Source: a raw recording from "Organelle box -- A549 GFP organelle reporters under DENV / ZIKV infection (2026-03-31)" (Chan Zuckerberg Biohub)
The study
Live A549 human lung adenocarcinoma cells, each well carrying one GFP-tagged organelle marker, were imaged in 3D on a spinning-disk confocal under four conditions: two uninfected wells, one Dengue-infected and one Zika-infected.

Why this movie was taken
It is one of 17 uninfected control fields (wells A6 and B6) with this marker; 9 Dengue and 9 Zika fields are the comparison. This field is from well B6, with no virus added. Left: GFP-tagged RAB11A, a marker for recycling endosomes, as a maximum projection that may not span the whole cell depth, shown with gamma 0.7; the brightest parts can saturate. Right: label-free phase of the same field, one plane, reconstructed from brightfield. Scale 0.352 µm per pixel, so each panel is about 210 µm wide. There are only 4 frames, at 0, 6, 12 and 18 h after the first; cells can move, divide or detach unseen between them. In the infected wells filming began a few hours after virus was added. Contrast is fixed, with no correction for bleaching, drift or focus. Fields of one well may overlap and are not independent replicates. The field was not chosen for what it shows.

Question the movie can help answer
Without virus, what do the RAB11A signal and the cells look like over 18 h, and does anything change?

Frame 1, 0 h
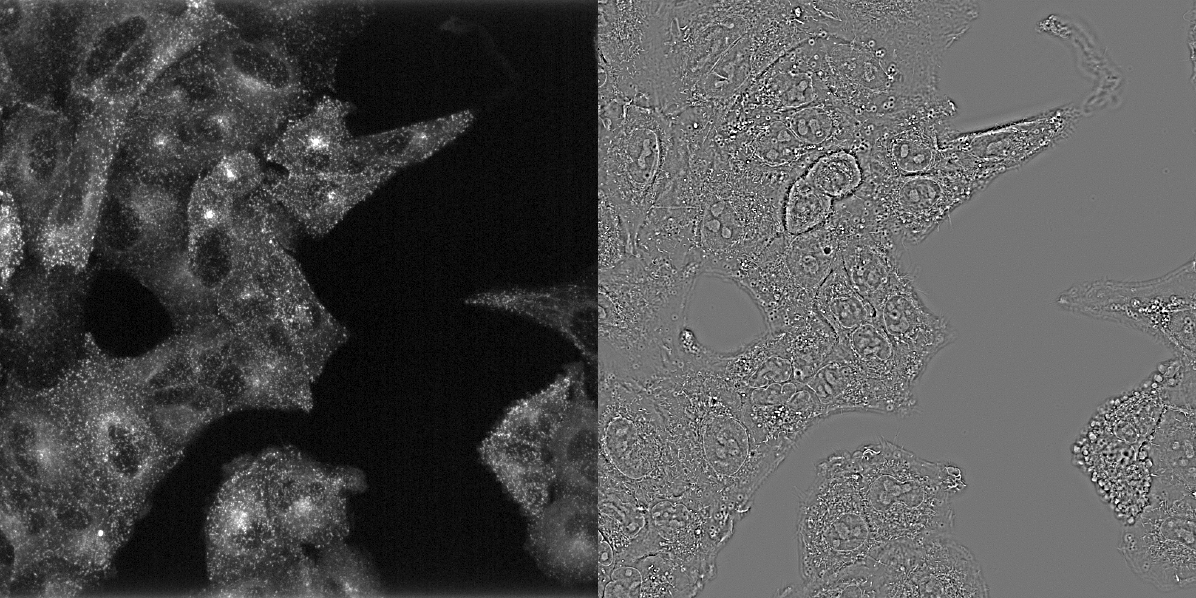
These A549 cells recycle membrane through RAB11A, a small GTPase that, when GTP-bound, recruits motors and tethers to recycling endosomes. Work in other cells shows internalised receptors passing through a RAB11A compartment near the centrosome, then riding vesicles along microtubules and actin back to the plasma membrane. Flaviviruses rearrange host membranes, so this virus-free field shows how much the compartment varies through ordinary growth, movement and division. Frames six hours apart can compare its layout but cannot follow individual vesicles.

At the start the pathway looks organised and typical. Many cells hold a compact RAB11A cluster beside the nucleus, probably the pericentrosomal compartment, while fine puncta fill the cytoplasm out to cell margins and pointed protrusions; nuclei largely exclude the marker. Diffuse signal could be cytosolic GFP-RAB11A or out-of-focus vesicles. Cells differ in brightness, through expression, thickness or the depth sampled.

The cells form a spread, joined sheet with a gap inside it, separate islands and plenty of free space to move into. Two rounded, adjoining cells, each with a nucleus and a bright RAB11A focus, are probably recent daughters, though no division was seen. One cell at an island edge is packed with coarse granules or vacuoles, so even without virus the population is not uniform.

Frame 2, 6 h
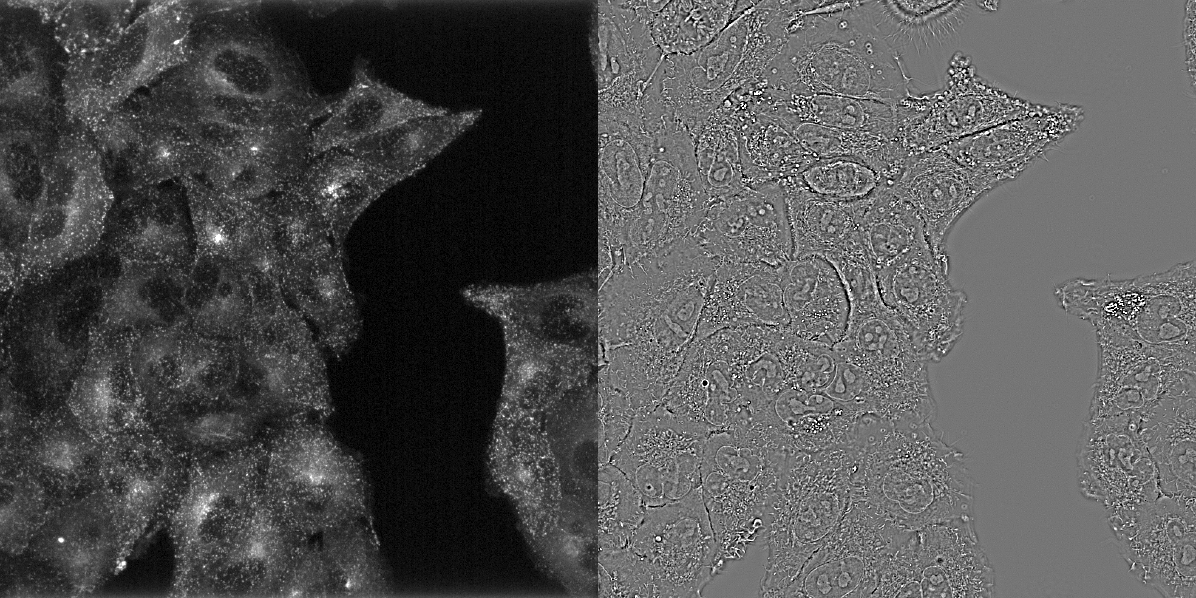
The A549 sheet has spread and joined up while its recycling compartment keeps the same basic layout. Cells now occupy about 74% of the field, up from 66%. They cover the internal gap, and the lower island has met the main sheet, leaving only a small notch. The right-hand island has filled its concave edge, advancing about 20-25 µm there. Crawling and spreading probably closed most of this space, with division possibly contributing; six-hour steps hide the routes taken.

RAB11A still forms juxtanuclear clusters with puncta out to the margins, including those facing open space. Some clusters are compact and others are diffuse clouds, a spread that could reflect cell shape, cell-cycle stage or the depth sampled. Recycling endosomes can return integrins to moving edges in other cells (PMC6356010), but no delivery is visible here.

The rounded pair is gone as a pair, consistent with daughters flattening. One raised, lens-shaped cell about 27 µm long lies near their old place; it could be a daughter still respreading or another cell rounding up. A round cell with radiating fibres, cut off by the upper border, is probably rounded for mitosis, its fibres keeping it anchored. The granule-packed cell is not identifiable at its old place, so its fate is unknown.

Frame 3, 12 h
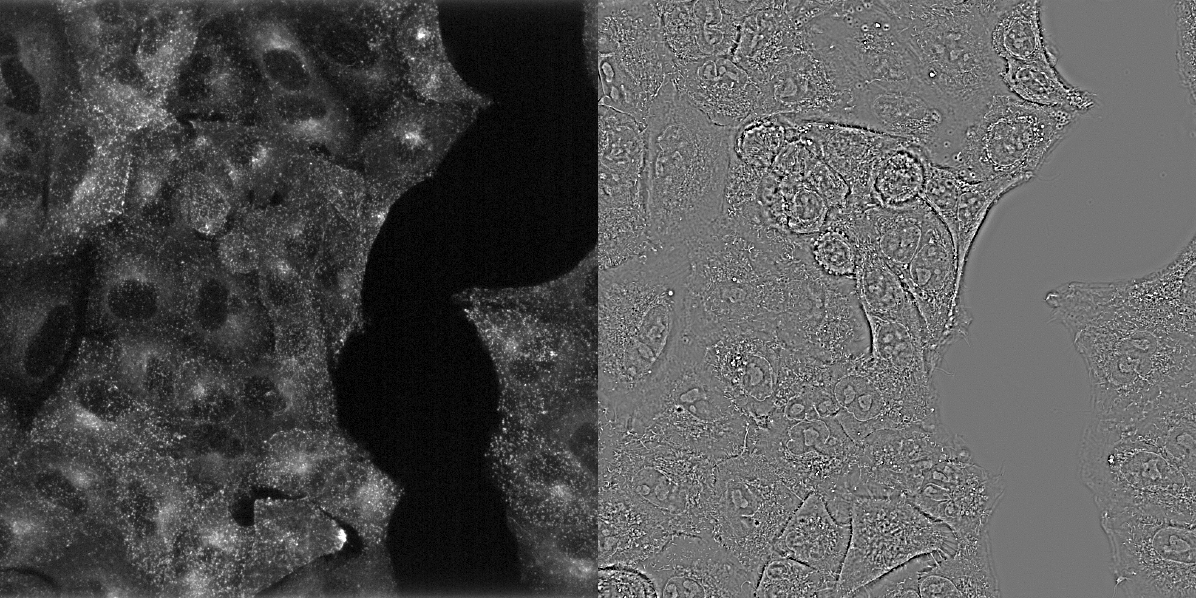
The A549 sheet keeps advancing, but unevenly: cells have filled the bay above the pointed protrusion, while the channel facing the right-hand island has hardly narrowed at mid-height, where it is still about 40-55 µm wide. Crawling, spreading and incoming neighbours probably all contribute. Along the bay below the protrusion the border has become a smooth, taut concave arc lined by slender cells, as if under tension. The rounded cell at the upper border is no longer recognisable, so its suspected mitosis remains unconfirmed.

Several compact, rounded cells now crowd together inside the sheet. Some have visible nuclei, so they could be recent daughters respreading, though crowded cells piling up or detaching would look similar. Two of them carry RAB11A puncta across the rounded body, whereas flat neighbours range from juxtanuclear clusters to sparse puncta around large, dark nuclei.

Near the bottom, a straight-sided cell bordering a narrow RAB11A-poor cleft has an intense, saturated patch at one corner. Short parallel fibres fan from that corner across the cleft, so its edge has probably pulled back, leaving retraction fibres; the patch may be endosomes or membrane bunched there. Elsewhere the compartment keeps its clusters-plus-puncta layout, so this uninfected population reshapes itself without any field-wide recycling change.

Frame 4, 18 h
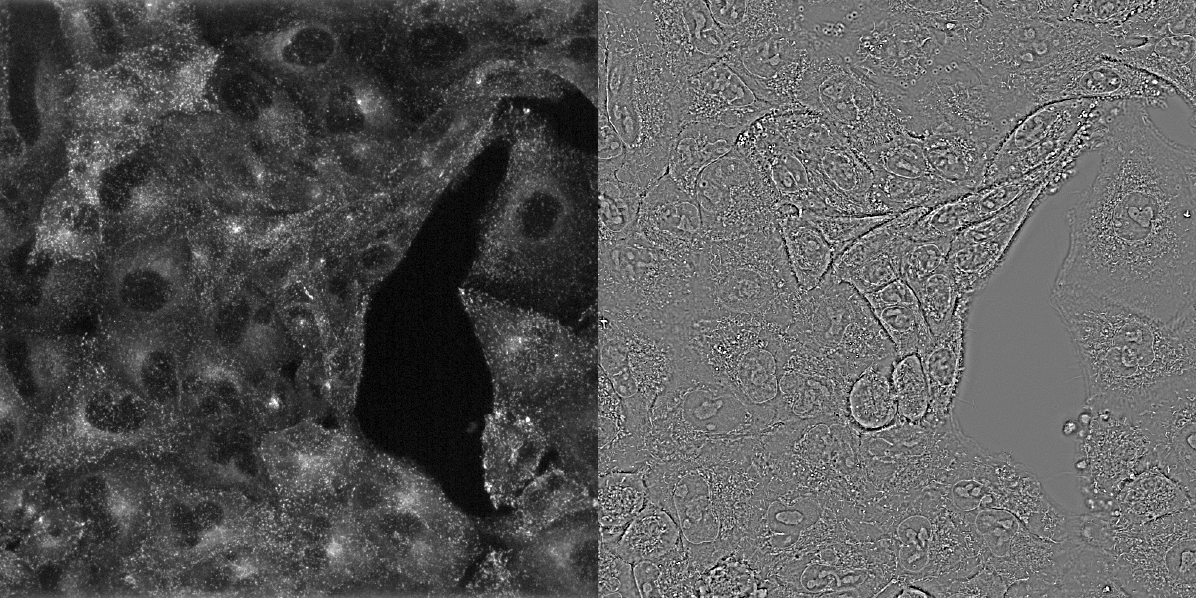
The A549 sheet and the right-hand island have met above and below, enclosing the channel as a gap, and cells now occupy about 93% of the field, up from 79%. Migration probably did much of this, on both sides: a very broad, flat cell occupies the island's upper flank, while long, slender, aligned sheet cells reach along the gap to meet it. Flattening alone cannot explain the filling since 0 h, because visible nuclei have risen from roughly 40 to roughly 60, at least as fast as the covered area, so cells must have moved in or divided. Taut borders beside the gap suggest actomyosin tension, though actin is unlabelled.

RAB11A puncta run loosely along the elongated cells, no more sharply aligned than in many other places, whereas the broad cell has a diffuse perinuclear halo and fine puncta without one dominant cluster. The layout thus varies between cells, but the field shows no consistent shift over 18 h.

The crowded rounded cells have given way to angular, flatter ones, still closely packed, favouring respreading over mass detachment, though individuals cannot be matched. Two rounded neighbours near the gap could be new daughters. On the island's lower edge, rounded bodies beside a granular cell with patchy RAB11A could be blebs or debris of local death; if so, isolated stress occurs without virus.

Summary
A549 cells return internalised membrane and receptors to their surface through recycling endosomes, where GTP-bound RAB11A recruits motors and tethers. At 0 h the marker formed juxtanuclear clusters, probably pericentrosomal, with puncta reaching the cell margins. The cells formed a sheet with an internal gap and separate islands, covering about 66% of the field. By 6 h (74%) they had covered that gap and the lower island had joined the sheet. By 12 h (79%) they had filled the upper bay, while rounded cells crowded inside the sheet. By 18 h (93%) the sheet and right-hand island had met above and below, enclosing the remaining gap between slender, aligned cells and a very broad one. Visible nuclei rose from roughly 40 to roughly 60 by 18 h, at least as fast as the covered area, so cells moving in and dividing, rather than flattening alone, filled the space. Rounded pairs suggest that division contributed, but no division was seen. RAB11A kept its clusters-plus-puncta layout while its arrangement varied between cells. Actual recycling, meaning cargo uptake and return, was not measured.

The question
The movie answers partly. Without virus, RAB11A appears as clusters, perinuclear clouds and scattered puncta in all four frames, with large differences between neighbouring cells. The clear change is in the population: open space at 0 h is progressively occupied at 6, 12 and 18 h. No wholesale dispersal or collapse of the compartment appears. Mean RAB11A signal per cell area stays within about 7% of its starting value, with no steady fade, and fine puncta show no steady trend. The brightest compact foci stay similar in number (21, 16, 19 and 19) while cells cover more area, so their density falls from about 7 to 5 per 10,000 µm², mostly by 6 h. Density also fell from 0 h to 18 h in three other uninfected fields, so a modest drop is no sign of infection; moderately bright foci show no steady trend. The flat mean signal makes bleaching an unlikely cause, but cell turnover in the field, cell shape, focus and sampled depth remain possible. Six-hour intervals cannot exclude short-lived changes or show vesicle traffic, and this field alone establishes no difference from infected cells.

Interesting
1. RAB11A clustering may follow cell spreading. Several smaller cells hold compact foci at 0 h, whereas the broad cell at 18 h has a diffuse halo. Flattening could disperse the compartment, or expression and sampled depth could mislead. Confidence is low to moderate. Plate cells on micropatterns of different areas, label centrosomes, and measure clustering in full-depth stacks.

2. Cells beside the closing gap become slender and aligned, with taut borders at 12 and 18 h. A shared actomyosin cable or tension along the edge could shape them; in other epithelia concave edges close by purse-string-like movement and convex ones by crawling (PMC12527913). Confidence is moderate for the alignment, low for the mechanism. Image actin and myosin II, then cut the edge by laser or inhibit ROCK.

3. Granular cells appear on the right-hand island's edge at 0 h and again at 18 h, when patchy RAB11A and rounded bodies accompany them. Beaded margins also occur on the main sheet's protrusion at 6 h and on its slender cells at 18 h, and another uninfected field has a granule-packed cell on a free edge, so this is not peculiar to one island. It could be vacuolation, blebbing or death at exposed margins, though the cells need not be related. Confidence is low. Image every few minutes with annexin V, a caspase reporter and LysoTracker.

